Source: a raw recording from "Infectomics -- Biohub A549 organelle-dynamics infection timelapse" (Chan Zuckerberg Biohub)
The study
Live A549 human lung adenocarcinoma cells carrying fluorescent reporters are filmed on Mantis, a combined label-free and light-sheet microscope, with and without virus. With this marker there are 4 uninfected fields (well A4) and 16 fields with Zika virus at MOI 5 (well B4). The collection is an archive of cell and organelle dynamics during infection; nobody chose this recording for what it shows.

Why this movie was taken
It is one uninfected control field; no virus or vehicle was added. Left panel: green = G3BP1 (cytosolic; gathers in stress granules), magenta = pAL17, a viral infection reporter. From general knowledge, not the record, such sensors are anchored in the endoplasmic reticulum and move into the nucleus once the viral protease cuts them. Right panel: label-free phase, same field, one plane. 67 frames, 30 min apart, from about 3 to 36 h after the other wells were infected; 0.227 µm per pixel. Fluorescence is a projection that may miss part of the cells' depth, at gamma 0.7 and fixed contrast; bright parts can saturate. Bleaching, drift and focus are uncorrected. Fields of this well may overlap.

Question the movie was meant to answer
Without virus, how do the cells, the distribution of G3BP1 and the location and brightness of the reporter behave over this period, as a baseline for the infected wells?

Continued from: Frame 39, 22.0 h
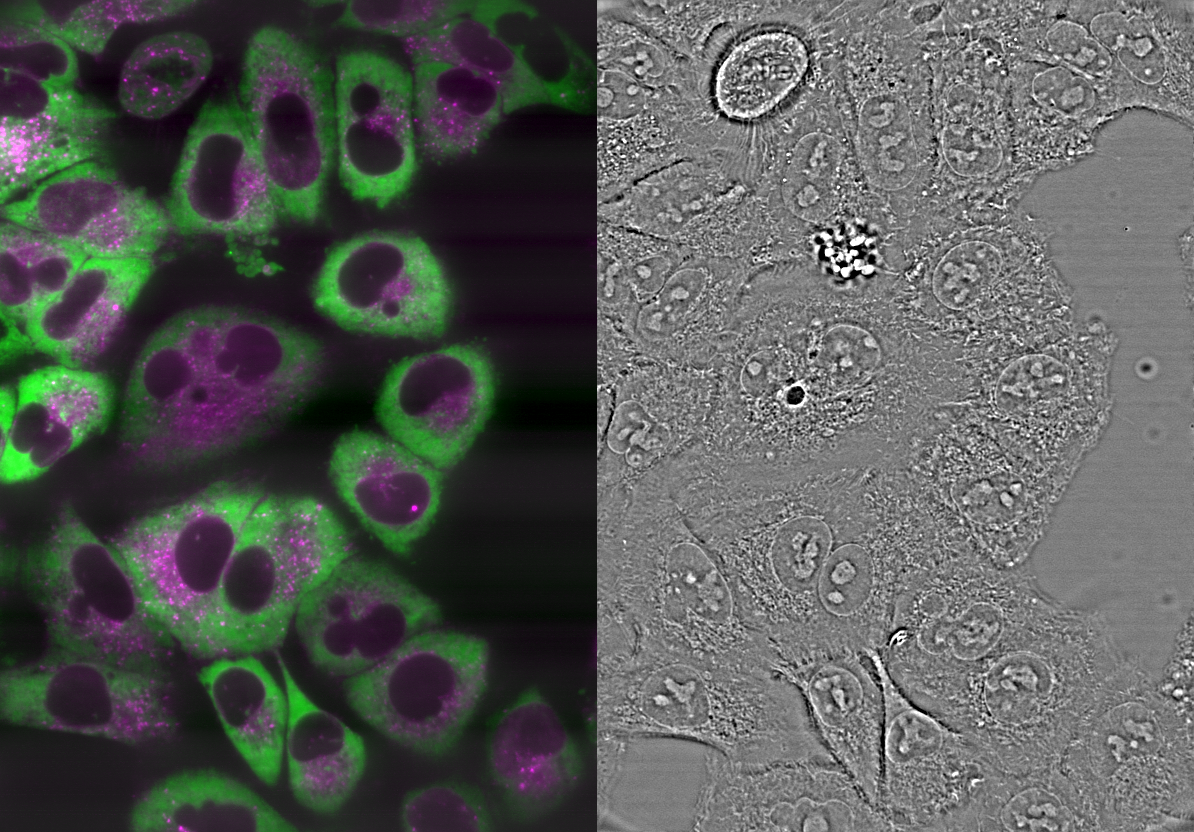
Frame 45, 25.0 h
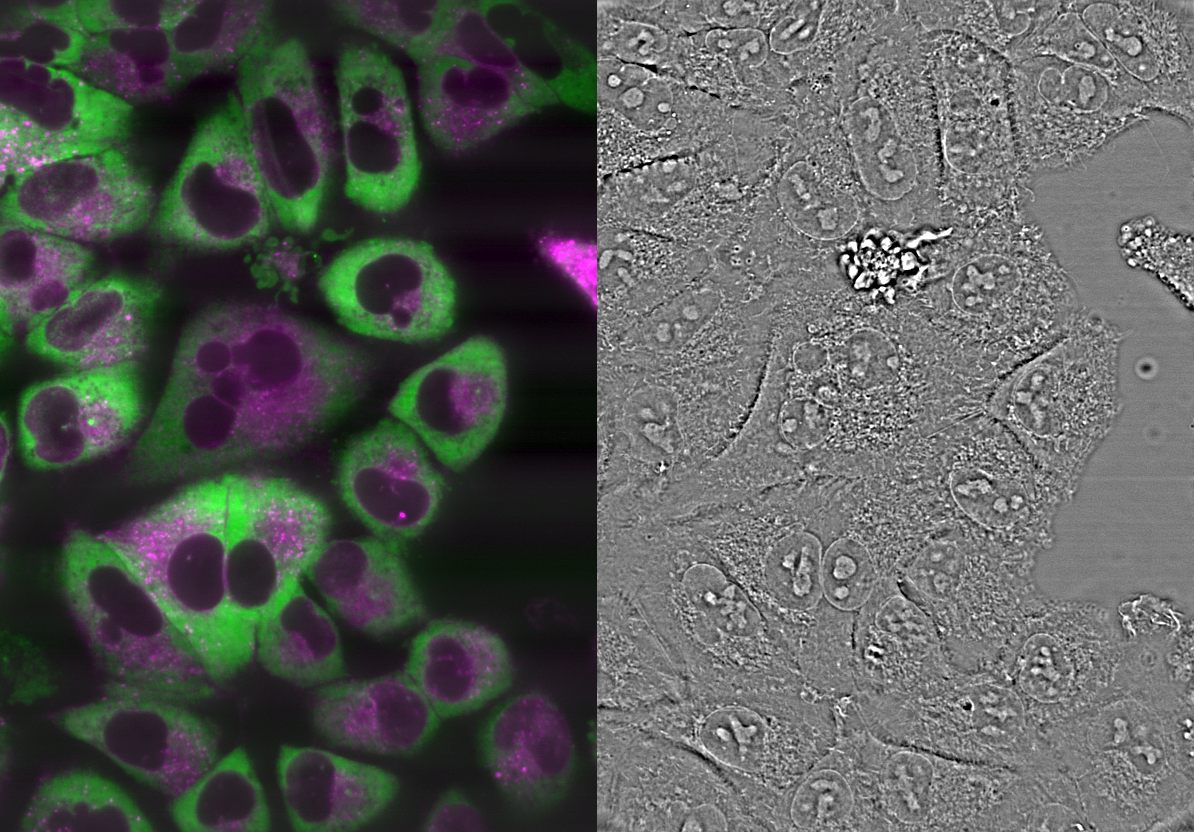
Proliferation continues: three more cells divide. The upper-edge cell has two daughters by 22.5 h. Beside the brightest pair, the neighbour with the lobed nucleus rounds by 23.0 h, G3BP1 surrounding a dark chromosome band, and has divided by 23.5 h. The cell beneath it loses its G3BP1-free nucleus at 23.0 h, is in anaphase by 23.5 h and yields two daughters by 24.0 h.

In one left-hand cell, a single juxtanuclear G3BP1 focus, faint until 22.0 h, becomes distinct by 22.5 h and persists to 25.0 h at three to five times its surroundings. A weaker one appears in a cell near the lower edge by 23.5 h. Like the focus the crossing cell carried earlier, these could be isolated condensates, aggregates or pericentrosomal material, but they lack the many scattered granules typical of acute stress. Small G3BP1-excluding spots around the first by 23.5 h may be vacuoles or lipid droplets.

The multinucleated cell's dark body breaks up from 23.0 h and is gone by 24.5 h, and shifting nuclei expose four profiles.

From 24.5 h an extremely reporter-bright, granular cell enters at the right edge. Saturation hides its nucleus, so high expression, autofluorescence and cleavage cannot be separated.

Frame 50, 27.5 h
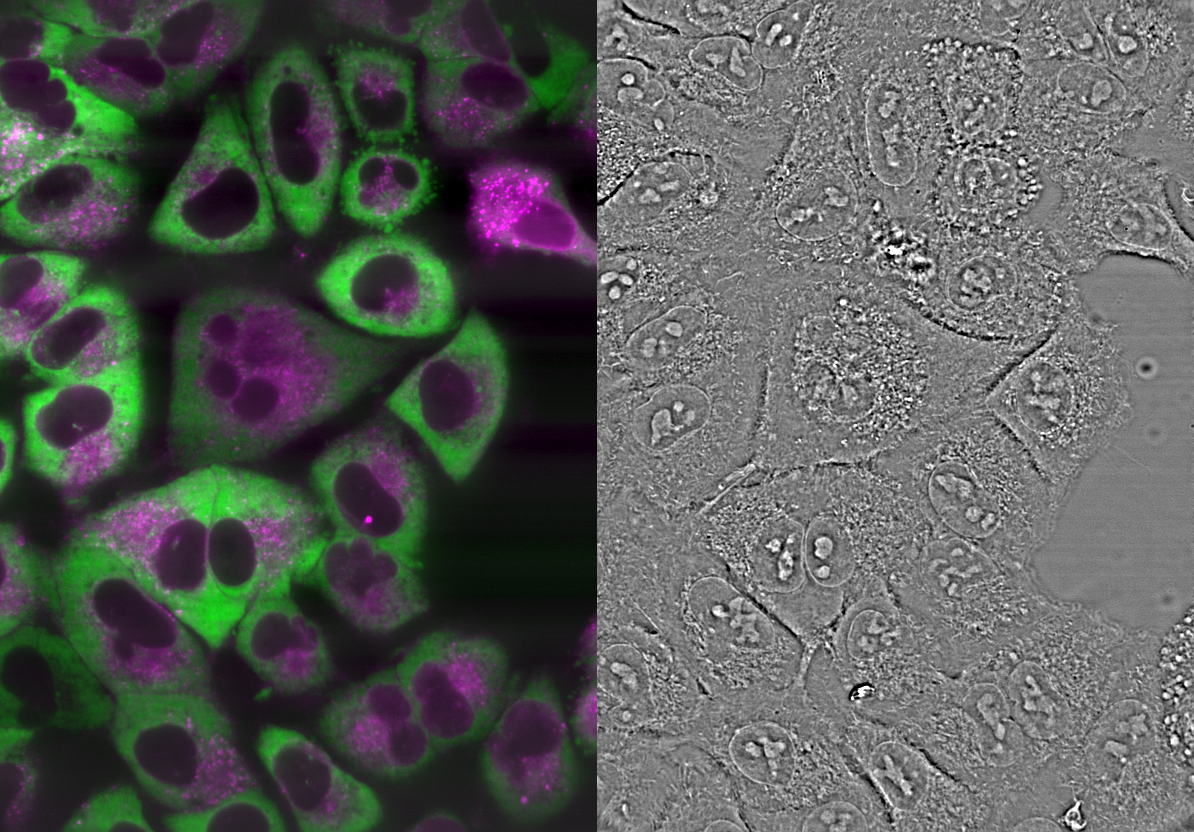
One more uninfected cell divides, the tall cell beside the upper group. By 25.5 h G3BP1 enters the space its nuclei occupied, as expected after envelope breakdown; at 26.0 h it is an oval on retraction fibres, and by 26.5 h it has become two daughters. Both later show nuclei that exclude G3BP1. They are ringed by G3BP1-containing blebs, probably from cortical tension before full re-adhesion; these are not stress granules.

The reporter-bright cell crawls in and spreads, exposing its nucleus by 27.5 h. Puncta crowd one side, and its nucleus carries a smooth signal three to four times its neighbour's. Yet the nucleus is only about half as bright as its own cytoplasm, the same proportion as in that neighbour. This fits high expression or overlapping cytoplasm better than virus-independent release, so nuclear brightness alone would be a poor sign of infection; the nuclear-to-cytoplasmic ratio is safer.

The multinucleated cell draws granular cytoplasm around and over its nuclei. That could be contraction or early mitosis, but several nuclear outlines persist. The apoptotic remnant loses nearly all fluorescence by 26.5 h while its shrinking phase image stays sharp, so this time its membrane has probably ruptured.

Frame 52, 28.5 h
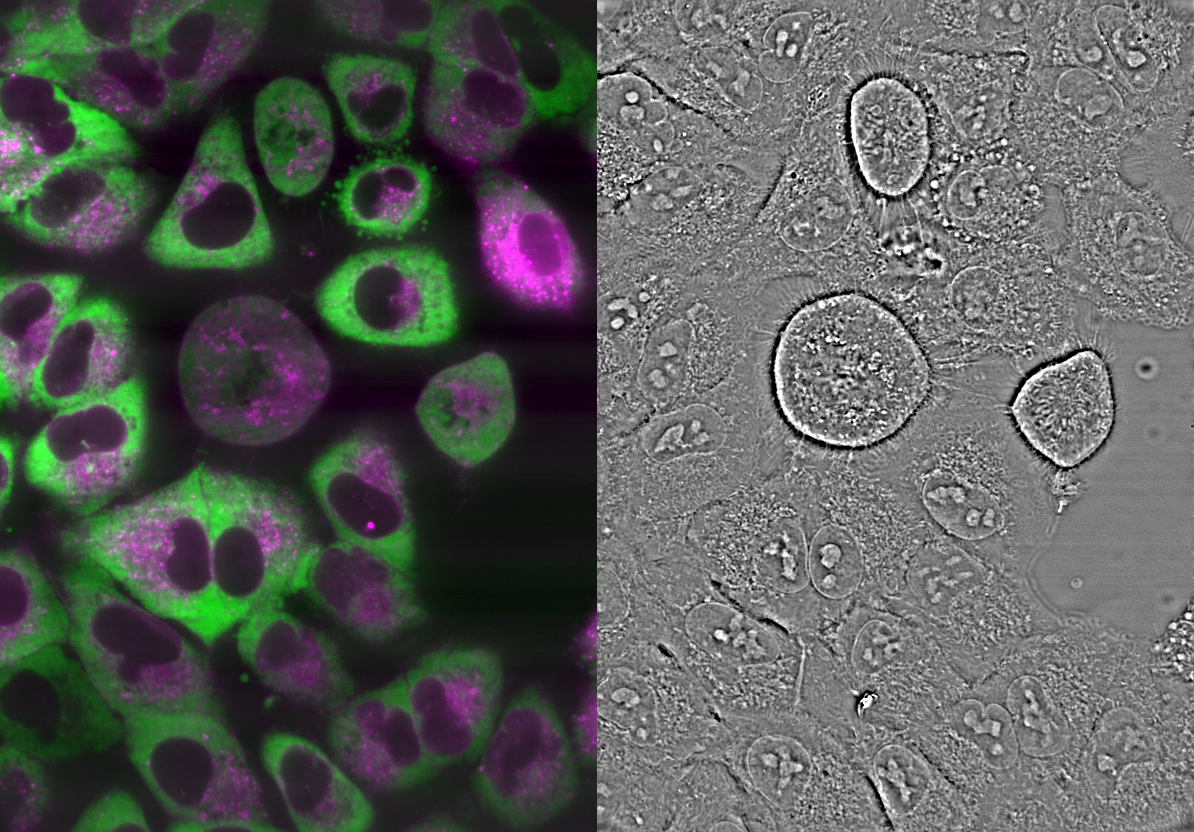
The multinucleated cell enters mitosis with all its visible nuclei together, settling the earlier choice between contraction and early mitosis. At 27.5 h its nuclei still exclude G3BP1; by 28.0 h their outlines have gone, leaving dark streaks among radiating reporter, probably chromosomes and endomembranes arranged along spindle asters. By 28.5 h it is a large sphere on retraction fibres, with reporter clumps around a G3BP1-poor centre. In fused cells, a shared pool of cyclin B-Cdk1 can synchronise nuclei this way. Extra chromosomes and centrosomes could make its spindle multipolar, but that is not visible yet.

Two normal-sized cells follow, the tall upper one and the one bordering the gap. Both keep G3BP1-free nuclei at 28.0 h, then lose them and round up by 28.5 h, reporter mixing among dark chromosome-like patches without cleavage.

The upper blebbing daughter flattens and loses most blebs; its sister keeps them. The reporter-bright cell retains its smooth nuclear signal. No clear stress granules form.

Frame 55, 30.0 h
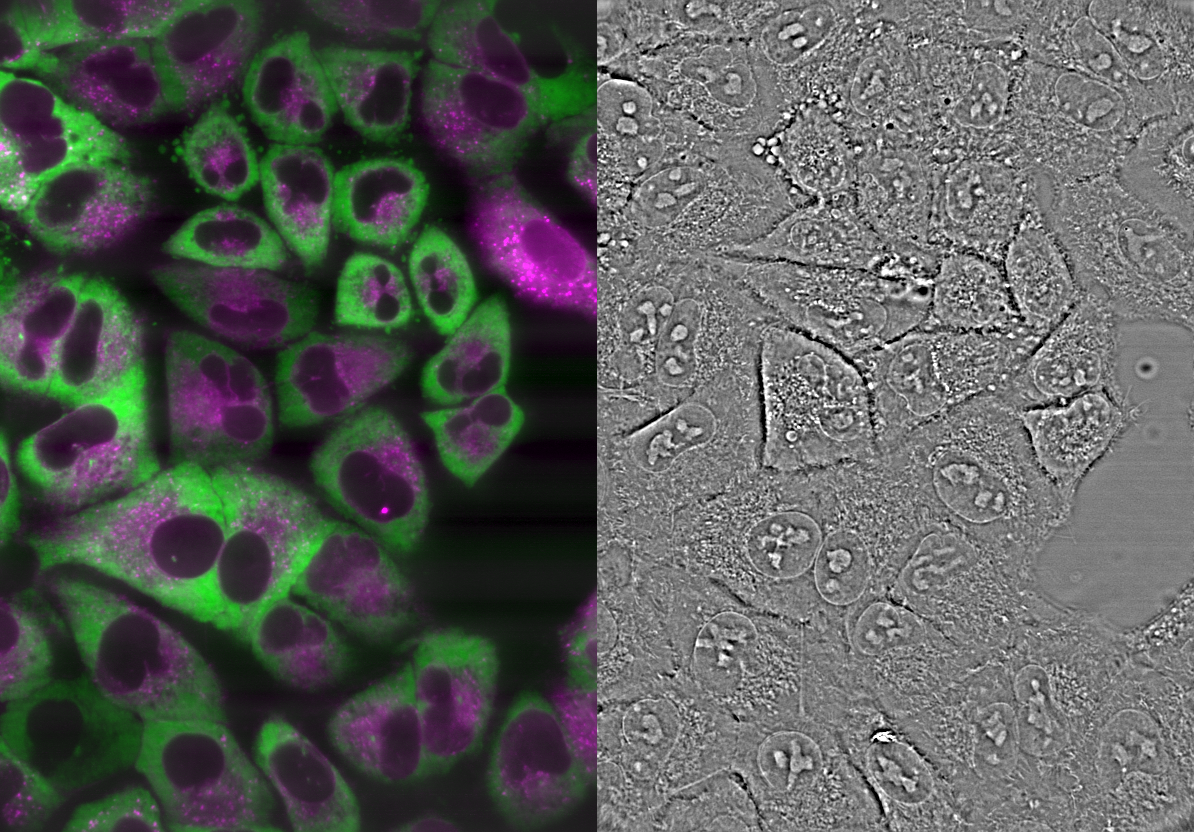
The multinucleated cell now divides into three, so its spindle was almost certainly multipolar. A sphere at 28.5 h, it is three bodies by 29.0 h, and by 30.0 h each has spread with lobed or multiple G3BP1-free nuclear profiles. Extra centrosomes probably supplied the extra poles; such divisions usually missegregate chromosomes, leaving aneuploid daughters, though DNA is not labelled and some cytokinesis could still regress.

Four ordinary cells also divide in two. The tall upper cell and the gap-bordering cell are in cytokinesis at 29.0 h. The triangular cell and the cell right of the multinucleated one have intact nuclei at 28.5 h, lose them by 29.0 h and reach anaphase by 29.5 h, G3BP1 filling the midzone between chromosome bands. Both are daughter pairs by 30.0 h, so mitosis takes about 1.5 h or less.

Reporter lies between and over the re-forming nuclear lobes, again mimicking entry without supporting cleavage. The remaining blebbing daughter loses most blebs; no clear stress granules form.

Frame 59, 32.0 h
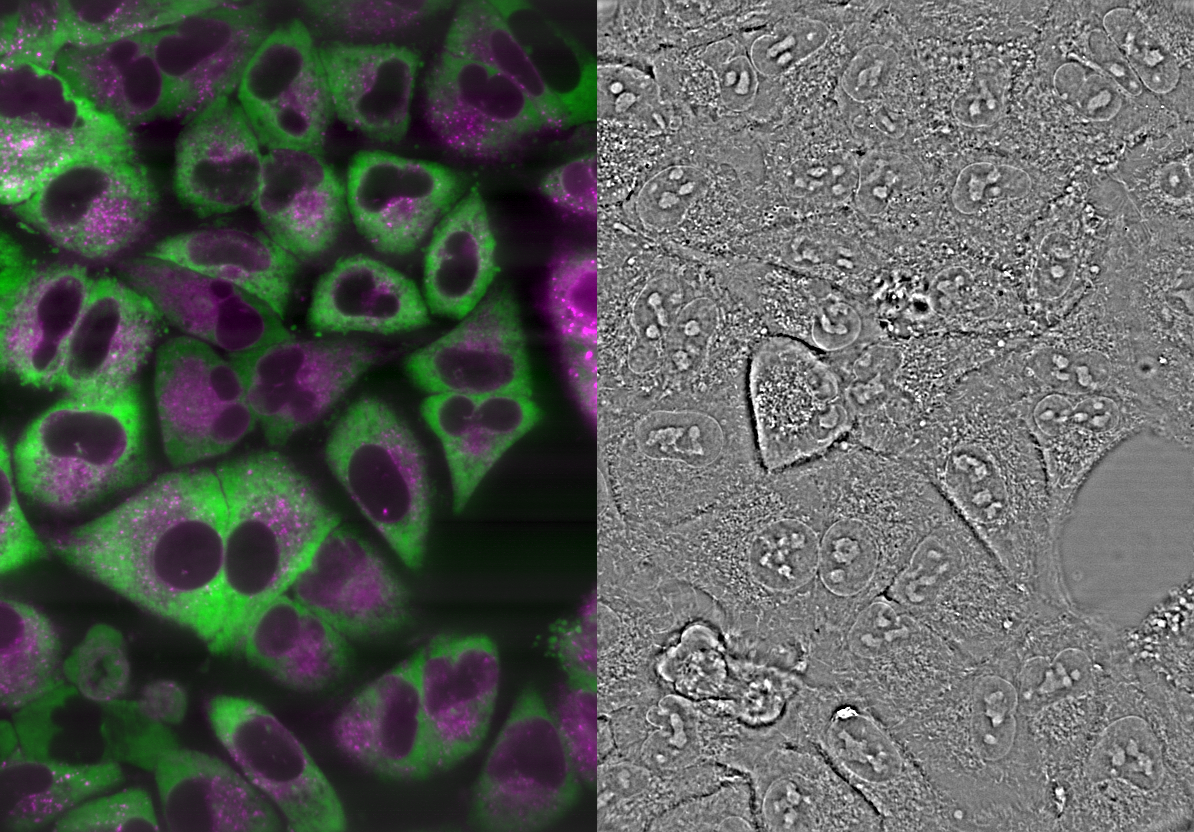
Daughter nuclei keep reshaping after mitosis in this interval, while another cell enters division. The cell at lower left still has an intact nucleus at 30.5 h. By 31.0 h it is contracting, with its nuclear boundary gone and reporter radiating around a darker centre, probably prometaphase. It is a sphere at 31.5 h and two unequal, blebbing bodies by 32.0 h. Cytokinesis is likely, but early apoptosis remains possible until nuclei re-form.

The gap-bordering daughters spread into the open space. In the upper one, separate nuclear lobes become a single oval by 31.5 h as reporter clears from between them; its sister keeps two lobes with a thin reporter line at their junction. This supports endomembrane held in folds, not cleavage.

The multinucleated cell's three daughters stay separate, so cytokinesis has held so far, but their nuclei remain lobed or multiple, consistent with missegregation. The left daughter stays thick-edged.

A second strongly reporter-bright cell enters beside the gap from 31.0 h, so the first was not unique; expression simply spans a wide range. The isolated nuclear reporter spot dims. No clear stress granules form.

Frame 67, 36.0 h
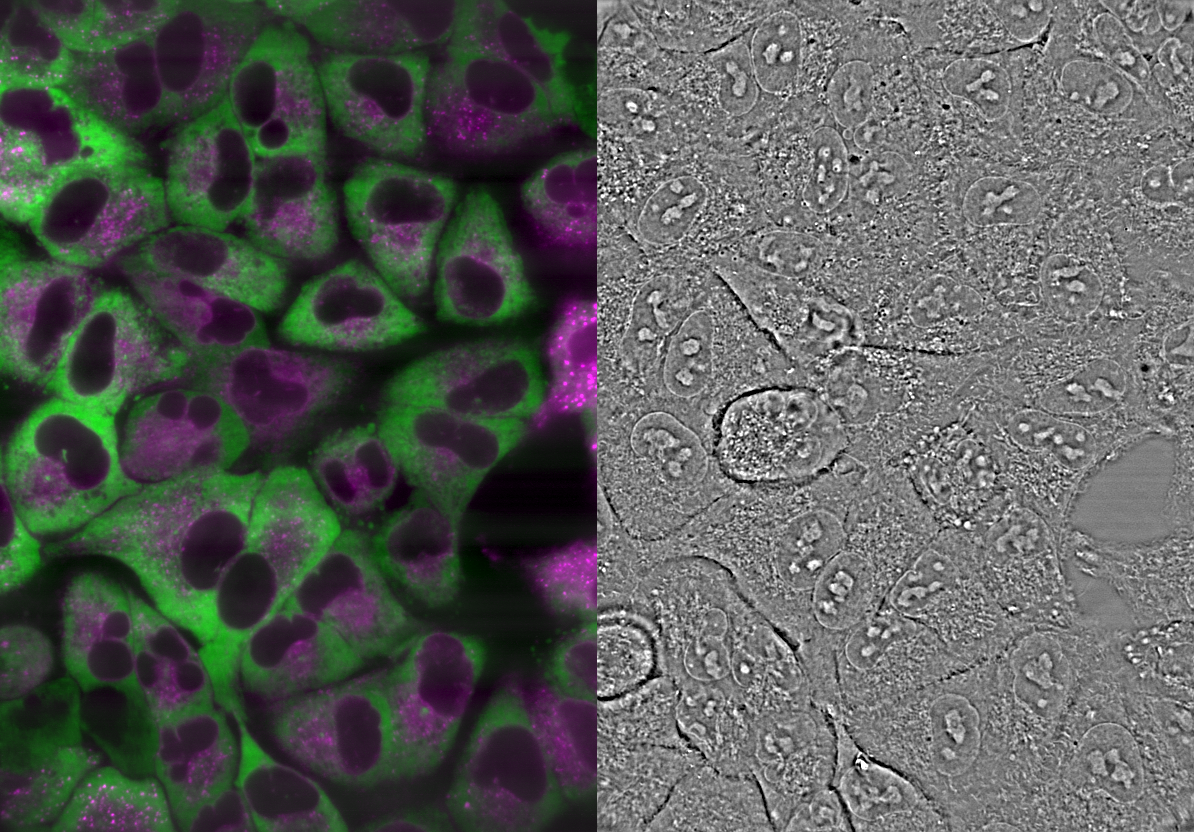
Proliferation continues to the end of this uninfected control. The two blebbing bodies at lower left re-form G3BP1-free nuclei by 33.0 h and flatten, so cytokinesis, not apoptosis, was right; their nuclei stay lobed or multiple. The spindle-shaped cell beside the brightest pair loses its nuclear boundary at 32.5 h and is two daughters by 33.5 h. It carried the isolated nuclear reporter spot, which is not obvious in either daughter. One daughter is compact and rough-edged again at 36.0 h, with reporter between its nuclear lobes. A bottom cell loses its envelope by 33.5 h and divides by 34.5 h. Beside it, a cell with G3BP1 but almost no reporter loses its nucleus at 34.5 h, is two blebbing bodies at 35.0 h and rebuilds nuclei by 35.5 h. Another at the left edge is spherical from 35.5 h, probably in mitosis.

The multinucleated cell's left daughter rounds further, but small nuclear profiles persist, so this is not clearly mitosis; poor adhesion or stress after missegregation is possible. Neighbours narrow the open gap.

The baseline therefore includes repeated division, occasional death, and single juxtanuclear G3BP1 foci in a few cells, but no clear granule response. Reporter between nuclear lobes or overlying nuclei is its main mimic of cleavage, and some cells hardly express it.

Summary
These uninfected A549 cells kept growing, crawling and dividing from 3 to 36 h, turning scattered groups into a nearly closed layer. At mitosis, cells rounded on retraction fibres, G3BP1 entered the former nuclear space as the envelope broke down, and reporter clustered with what are probably endomembranes. Daughters then rebuilt nuclei that excluded G3BP1 and flattened, often within 1.5 h of envelope loss (3.5–4.5, 8.5–9.5, 16–17.5, 23–24 and 28–30 h). Between divisions, cells polarised, ruffled, crossed one another without fusing, and sometimes blebbed and recovered.

One rounded cell died by 6.0 h, probably by apoptosis. Its remnant drifted in and out of the light sheet, still holding G3BP1, and lost it for good only around 26.5 h. A multinucleated cell entered mitosis at 28 h and became three bodies by 29 h. G3BP1 stayed largely diffuse, as expected if translation was not broadly arrested. Reporter stayed mostly juxtanuclear, but from about 10 h it dimmed steadily, to roughly half by the end, while G3BP1 lost about a third.

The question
The movie answers clearly for cell behaviour and G3BP1 in this field, and partly for the reporter. Cells proliferated with rare death, and no cell made scattered granules. The exceptions are single juxtanuclear G3BP1 foci in a few cells, clearest at 7.5–16 h and 22.5–26.5 h; the first cell went on to divide normally. Reporter showed no convincing cleavage. Overlap (12–13 h), mitotic mixing (28–28.5 h) and nuclear clefts or lobes (15.5, 30–32 h) mimicked nuclear entry. One reporter-bright cell had a raised nuclear signal (27.5 h), but its nucleus was only about half as bright as its cytoplasm, as in a neighbour. At least two cells had G3BP1 but almost no reporter, so a dark nucleus need not mean an uninfected cell. By contrast, in two infected fields many nuclei fill with reporter to above their cytoplasm, and scattered G3BP1 foci multiply in the second half; two other control fields show no such rise in foci. The dimming recurs in those two control fields and affects both markers, so bleaching is likely, though focus and turnover are not excluded. One field cannot give rates for the well.

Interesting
1. The multinucleated cell lost all its visible nuclei together and split three ways (28–30 h). Extra centrosomes probably made a multipolar spindle, generating aneuploid daughters. I am confident of the division, less of the cause. Labelled centrin and histone H2B, with longer tracking, would test spindle poles, segregation and daughter survival.

2. Reporter lay between nuclear lobes after several divisions, and in one daughter cleared as the lobes became one oval (30–31.5 h). Endomembrane may be trapped during envelope reassembly, then expelled. Confidence is moderate, because rotation could hide lobes. Lamin and SEC61B imaging in three dimensions, with an uncleavable reporter, would test this.

3. One crawling cell kept a single G3BP1 focus, two to five times brighter than its surroundings, for over eight hours among its juxtanuclear reporter puncta (7.5–16 h). Acute stress granules are usually many and short-lived, so this may be an aggregate or a pericentrosomal body, perhaps from the tagged protein. The focus is clear; its identity is a guess. Staining for other granule proteins, poly(A) RNA and pericentrin, with endogenous G3BP1, would separate these.

